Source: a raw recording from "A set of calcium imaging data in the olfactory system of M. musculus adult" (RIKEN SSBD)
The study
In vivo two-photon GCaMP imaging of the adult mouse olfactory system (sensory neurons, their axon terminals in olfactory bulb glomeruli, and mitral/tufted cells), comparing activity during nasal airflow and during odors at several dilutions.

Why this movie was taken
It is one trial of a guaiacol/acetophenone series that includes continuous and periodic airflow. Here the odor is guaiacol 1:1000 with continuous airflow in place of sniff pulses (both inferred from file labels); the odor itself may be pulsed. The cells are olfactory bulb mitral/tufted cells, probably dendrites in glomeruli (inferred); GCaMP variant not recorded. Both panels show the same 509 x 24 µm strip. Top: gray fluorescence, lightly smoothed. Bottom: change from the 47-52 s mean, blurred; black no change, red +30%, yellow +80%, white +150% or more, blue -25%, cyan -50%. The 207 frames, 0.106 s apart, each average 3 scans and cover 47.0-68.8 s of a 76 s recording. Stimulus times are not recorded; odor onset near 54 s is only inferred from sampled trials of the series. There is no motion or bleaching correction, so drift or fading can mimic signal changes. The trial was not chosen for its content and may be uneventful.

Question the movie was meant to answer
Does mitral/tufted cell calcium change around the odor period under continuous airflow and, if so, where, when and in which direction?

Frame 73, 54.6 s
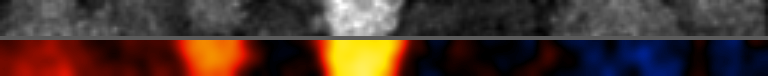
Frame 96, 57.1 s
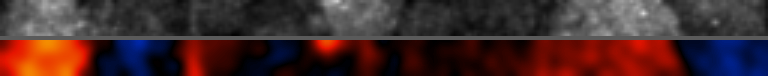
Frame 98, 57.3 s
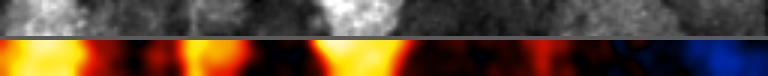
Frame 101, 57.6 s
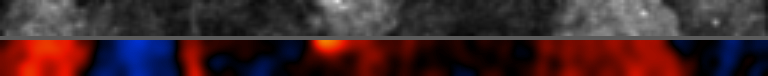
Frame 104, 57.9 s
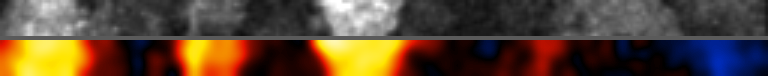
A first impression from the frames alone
One glomerulus beats in opposite phase to three odor-driven glomeruli. Seen: the widest glomerulus sits at or below its mean in the bursts (55.0, 57.3, 57.9, 58.4 s) and above it in the pauses (57.1, 57.6, 58.2, 58.7 s). The change fills the glomerulus and stops at its far border. Known: interglomerular and granule-cell inhibition can give opposed signs, but so can an odor that suppresses a receptor or a valve that disturbs the flow driving tonic input. Inference: the low is locked to the odor pulse, and the trial cannot say whether it arises in the nose or in the bulb.

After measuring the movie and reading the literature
A glomerulus that dims with each odor pulse
In one mouse olfactory bulb field under steady airflow, one glomerulus dimmed during every scored guaiacol pulse that brightened its neighbours and recovered between pulses, most likely ordinary odor-driven suppression whose origin, in nose or brain, was not tested.

The tests that would locate the cause are missing: no blank pulses, no sensory-terminal imaging, no block of inhibition. What follows is about one glomerulus in one field of view.

Under continuous airflow, guaiacol drives three glomeruli in bursts every 0.61 s, and the widest bright glomerulus does the reverse. In 16 of 16 scored bursts over two trials its signal is lower than in both flanking pauses. The beat has amplitude 0.15 dF/F, lies half a cycle from the compact responder, is absent before and after odor, and lies far outside time-shifted controls. The observation stands.

Its wording needs correction. A drop below the pre-odor level is weak in the two continuous-airflow trials: -0.157 against a baseline minimum of -0.131 here. The beat then climbs, so late lows are above baseline and pauses reach +0.3 to +0.5, with elevation lasting seconds after the odor. The change also leaks weakly past the far border in this trial.

The odor sets the sign. Acetophenone excites the same glomerulus in phase in 2 of 2 trials. Periodic airflow alone gives a beat of 0.34, which guaiacol lowers to 0.15, with an onset dip in 2 of 2 trials. That beat stays reduced after odor, so adaptation may contribute.

A late excitation could mimic an opposite beat. It predicts that the signal would fall as fast after the last pulse as between pulses. It does not: 18 of 18 pauses end in a fall averaging 0.29, but after the last pulse it falls only 0.07 and 0.09. A slow plateau could hide part of that decay, so this is strong but not final. Motion and detector effects are unlikely, although shift estimates carry a weak pulse-locked component. A valve effect is unlikely but untested.

The best reading is that each guaiacol pulse reduces airflow-supported activity and each pause releases it. The first reader was right that nose and bulb cannot be separated. Reduced receptor-neuron output, presynaptic inhibition and inhibition between glomeruli all remain; the nearest paper opened, PMC8059884, ties mitral/tufted suppression mostly to reduced glutamate input, which is only a prior here.

Suppressed glomeruli, inhalation-locked suppression and pulse-following cells are in print. What I did not find is pulse-by-pulse opposition under steady flow with release above baseline. The likely source paper could not be opened, and its Figure 8 or S8 may show this trace. I score it as a clean case of a known kind.

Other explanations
1. Delayed excitation, about half a period late. For: above-baseline pauses, peak after the last pulse. Against: the test in a check, 18 of 18 pauses end in a fall of about 0.29, versus 0.07-0.09 after the last pulse; periodic onset dips. A slow rising plateau could hide part of the decay in that test. About 10%.
2. Valve or flow disturbance without odor effect. Untested: no blank. For: this glomerulus is airflow-sensitive, and acetophenone excitation could hide a valve effect in it. Against: in 2 of 2 acetophenone trials the sniff-sensitive outer glomerulus beats at only 0.01-0.03 (weak, it is adapted or suppressed by then), and the weak opposite beat moves with odor: x 415-520 is opposite under acetophenone (r -0.54 to -0.68) but not under guaiacol in continuous flow (r 0.07 to 0.57). About 12%.
3. Motion, focus, scatter or detector droop. For: weak pulse-locked shift estimates; weak opposite beat in the far glomerulus. Against: r survives shift regression, fitted intensity gain still beats (about 0.19), the dim gap beside the brightest responder does not dip, and sign changes with odor. About 8%.

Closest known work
Nearest: PMC8059884 (opened, passages). Same: suppressive mitral/tufted glomerular calcium responses, usually with parallel glutamate suppression. Differs: inhalation-driven; no pulse-by-pulse opposite beat under steady flow in the passages read. What is left as new is only that pulse-by-pulse opposition with release above baseline in each pause, in one glomerulus.
PMC6597857 (opened, passages): phasic inhalation-locked suppression, 8 of 93 MC-odor and 5 of 240 sTC-odor pairs, also clean air; cells, not pulsed odor in steady flow.
PMC3027679 (opened, passages): suppressive-synchronized units under controlled rat nasal flow; spikes.
PMC9145232 (opened, passages): MT coupling to 2 and 20 Hz odor pulses, inhibitory types included, flow-compensated with blanks; electrophysiology.
PMC11908152 (opened, passages): suppression scales with excitation across MT glomeruli; not per pulse.
PMC8127944 (opened, passages): MT glomeruli track plumes; no negative-phase glomerulus in passages searched.
PMC7335155 (opened, passages): OSN antagonism in mixtures; cites Inagaki et al. 2020 on OSN inhibition (not opened).
PMC3610170 (opened): no relevant passage found.

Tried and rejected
Repeated frames and saturation: none. Time-shifted null: beat far outside. Shift regression: beat survives, with caveats. Lag search and deconvolution: zero lag with negative sign, but a periodic train cannot separate this from a half-period delay, so I compared falls in the train with the end of the train. Linear sum of sniff beat and opposite odor beat, by hand from a check: predicts about 0.24 at -62 deg, observed 0.150 at -67 deg in trial 23; amplitude does not match and phase is uncertain because fitted frequencies differ, so I do not rely on it. Blank pulses, sensory-terminal imaging and block of inhibition: not available.

